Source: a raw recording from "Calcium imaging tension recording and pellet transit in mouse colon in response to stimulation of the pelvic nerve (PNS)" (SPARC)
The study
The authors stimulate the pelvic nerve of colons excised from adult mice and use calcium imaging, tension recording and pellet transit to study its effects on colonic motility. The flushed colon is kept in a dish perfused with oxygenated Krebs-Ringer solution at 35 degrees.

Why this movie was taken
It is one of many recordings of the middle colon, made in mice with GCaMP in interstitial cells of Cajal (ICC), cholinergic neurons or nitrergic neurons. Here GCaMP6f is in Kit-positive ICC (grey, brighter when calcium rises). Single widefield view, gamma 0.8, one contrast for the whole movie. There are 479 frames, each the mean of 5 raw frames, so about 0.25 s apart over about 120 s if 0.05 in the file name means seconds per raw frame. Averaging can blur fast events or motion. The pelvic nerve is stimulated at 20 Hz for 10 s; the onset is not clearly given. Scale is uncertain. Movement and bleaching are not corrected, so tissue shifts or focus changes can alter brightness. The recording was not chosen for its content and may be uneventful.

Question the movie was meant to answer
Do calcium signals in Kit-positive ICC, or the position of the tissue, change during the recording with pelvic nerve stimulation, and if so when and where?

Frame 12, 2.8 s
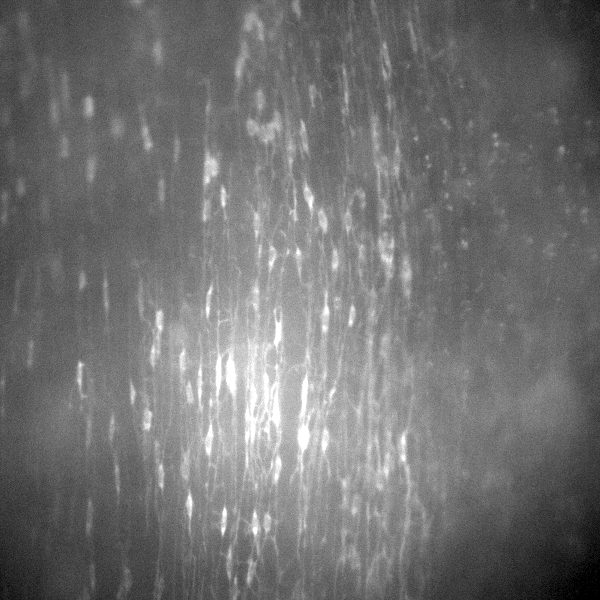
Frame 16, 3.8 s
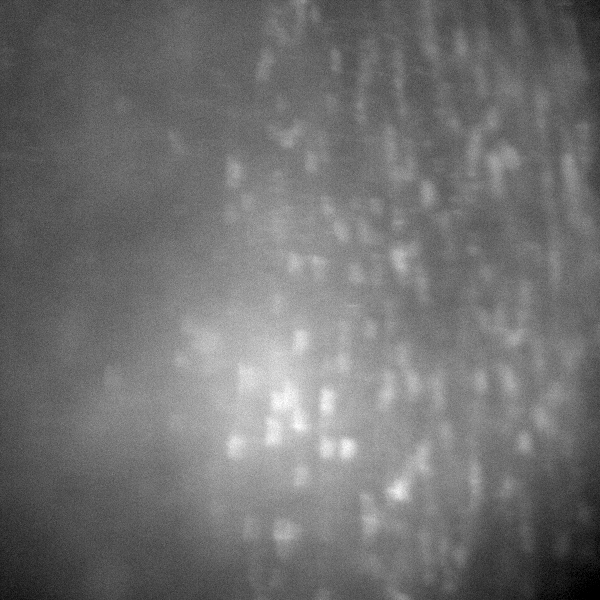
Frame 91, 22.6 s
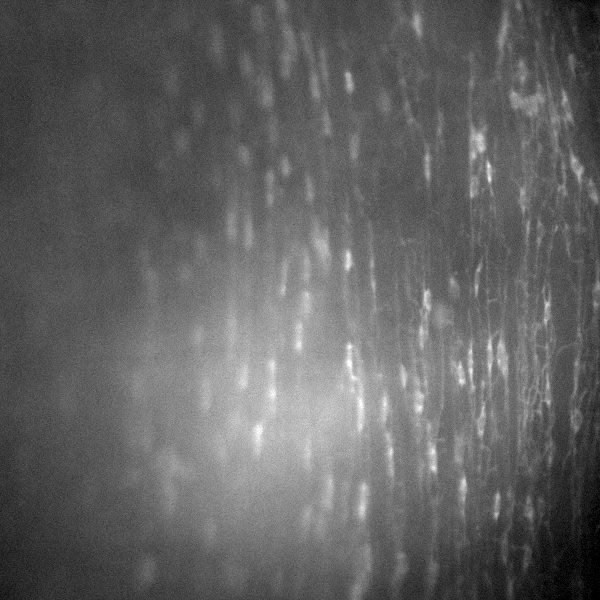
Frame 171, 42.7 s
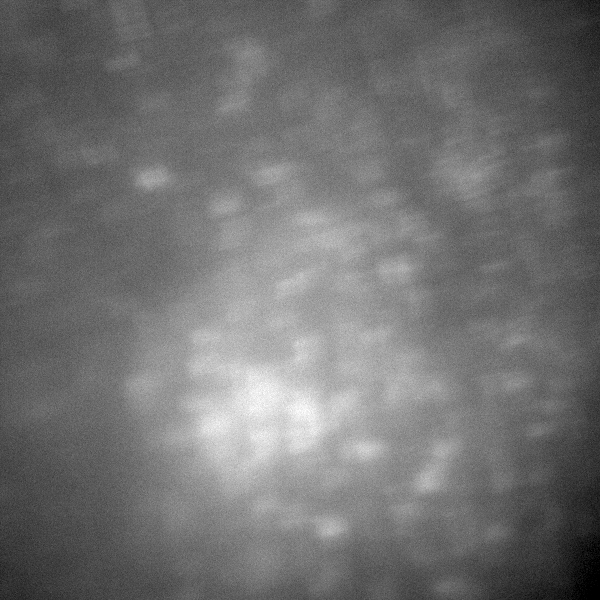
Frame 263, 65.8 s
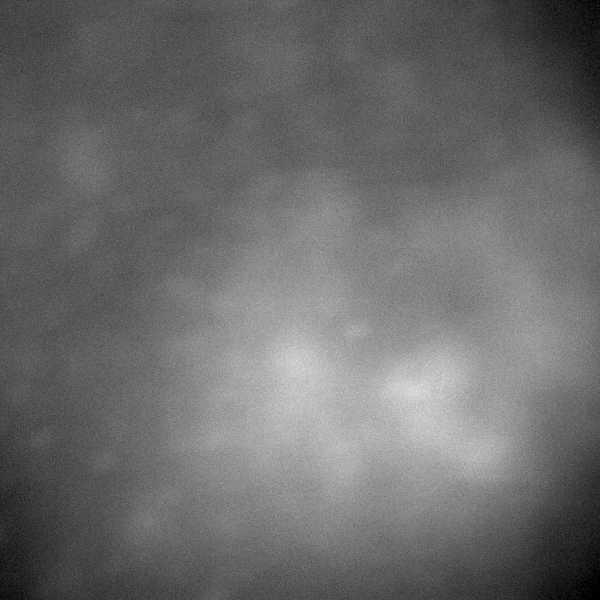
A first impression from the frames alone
Largest wall displacement, at a time shared by other recordings, is the best candidate nerve response. Seen: the wall jolts across the cells by at least six soma widths in a quarter second at about 31.5 s, then slides by most of the field from 33.5 to 39 s and returns, whereas earlier swings covered about a third of the field. From the notes: in four other recordings with the same protocol the wall also first exceeds its earlier speed at about 31-36 s. Inference: stimulation probably began near 30 s and evoked a contraction here or in neighbouring colon. In established physiology, pelvic parasympathetic input excites the colon largely through myenteric neurons.

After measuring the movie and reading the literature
Colon wall lurches just after pelvic nerve stimulation
In six of six recordings the mouse colon wall moved faster, within about 1 to 7 seconds of the time when a matching published protocol stimulates the pelvic nerve, than at any earlier time, which fits the nerve-evoked contraction that paper already reports.

No unstimulated or nerve-blocked recording and no stimulus log could be opened, so what follows shows timing; cause is inferred.

This colon is never still: the wall swings sideways throughout. Does the jolt and slide from about 31.5 s stand out as the response to the pelvic nerve?

It does, though modestly in this movie alone. Frame-to-frame tracking, checked against imposed shifts, gives a 40 px leftward step at 31.56 s and the fastest step of the movie, 46 px, at 32.31 s; the fastest earlier step is 31 px. The wall goes about 164 px left, then about 522 px right by 38.8 s. The jolt is about five, not six, soma widths. The slide's total size and return are uncertain, because later sharp frames could not be matched directly to early ones. A swing at 86 s also passes the earlier maximum (35 px/frame). Averaging five raw frames smears fast motion and can hide speed within a frame, but cannot create a shift at the same time in separate recordings.

The strength is that it repeats. In six of six movies, wall speed in the 8 s after 30 s exceeds that of the preceding 30 s. At pseudo-onsets from 40 s on, this holds in at most two of six. Random time shifts give such alignment in 0.05-0.35% of trials for six movies, and 0.6-1.7% for the five others. Evidence against uniqueness: four of six movies pass their early maximum again after 45 s, and other2 is fastest at 41.8 s.

The record gives no stimulus time. PMC11937701, which matches in mouse lines, stimulus, frame rate and duration, says pelvic nerve stimulation was delivered 30 s into each two-minute video. It reports an evoked contraction of middle colon with a distal pre-contraction at 2.5 +/- 0.9 s, and its caption describes movement trajectories. That this file belongs to that study is a strong inference. The first reader's guess is therefore supported. The route through myenteric neurons is the literature's, not tested here; a stimulation-linked mechanical pull is unlikely but not excluded. Whether ICC calcium itself responds cannot be told, since brightness follows focus.

One lead remains: the first movement is leftward in six of six, whereas the paper has spontaneous contractions moving right first. Image orientation is undocumented and four of six movies show larger leftward swings earlier, so this is weak. The finding is real, correctly read and already published; only its appearance in Kit-GCaMP6f recordings is additional, and expected.

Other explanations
1. Chance spontaneous contraction or phasic swings. For: wall speed passes the pre-30 s maximum again after 45 s in 4 of 6 movies. Against: 6 of 6 at 30 s against at most 2 of 6 at any pseudo-onset from 40 s; spontaneous neurogenic contractions about 1 per 5 min in the paper. About 3%.
2. Stimulation-linked mechanical or electrical artefact (touching the dish, electrode pull, direct muscle stimulation). For: abrupt first step in main; no blocker control can exclude it. Against: onset varies, 31.1-37.3 s, and movement outlasts it by seconds. In the one movie with muscle GCaMP (other5), brightness passes its pre-30 s maximum (81) at 33.6 s and peaks at 141 at 49.3 s, after any 10 s train begun at 30 s, though motion also affects brightness. About 4% as the whole cause; a contribution to the first step is open.
3. Tracking failure from focus loss. Against: every frame pair had a correlation peak above 0.35, the control was exact, smear is visible by eye. It can distort total amplitude, hardly timing. About 1%.
4. A part played by ICC calcium in the response: not a rival for the movement and not measured apart from motion; cannot tell.

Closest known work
PMC11937701 (opened) is the nearest. Same: split mouse middle colon, 20 Hz 10 s pelvic nerve stimulation at 30 s, movement tracks, evoked contraction. Differs: PNS is shown with tension and cholinergic neurons, not Kit-GCaMP6f ICC. What is left as new: only that the same movement is seen in four Kit-GCaMP6f recordings, which is expected.

PMC9837477 (not opened; search opening only): sympathetic nerve stimulation, guinea pig distal colon; different nerve and species.

PMC5889480 (not opened; search opening only): excitatory transmitters and ICC-DMP calcium in mouse small intestine; different organ, not pelvic nerve.

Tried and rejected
- Duplicated frames: none.
- Direct long-range registration to confirm total excursion and return: 0 of 8 later sharp frames gave a usable match to frame 12, so no claim of exact return.
- Brightness as a stimulus readout: a clear rise only in 1 of 6 movies (other5, muscle GCaMP). In other3, other4 and other6 brightness never passes its pre-30 s maximum; in main and other2 it does, mixed with focus.
- Rhythm change: in 1 Kit movie (other4) brightness peaks go from about 9.3 s to about 6.2 s apart and lengthen again; main and other3 stay near 4 s. Not a shared effect.
- Path in a fixed 30-40 s window: beats every non-overlapping 10 s window in 6 of 6 movies, but narrowly in other2 (471 against 427 px) and other6 (341 against 302 px).

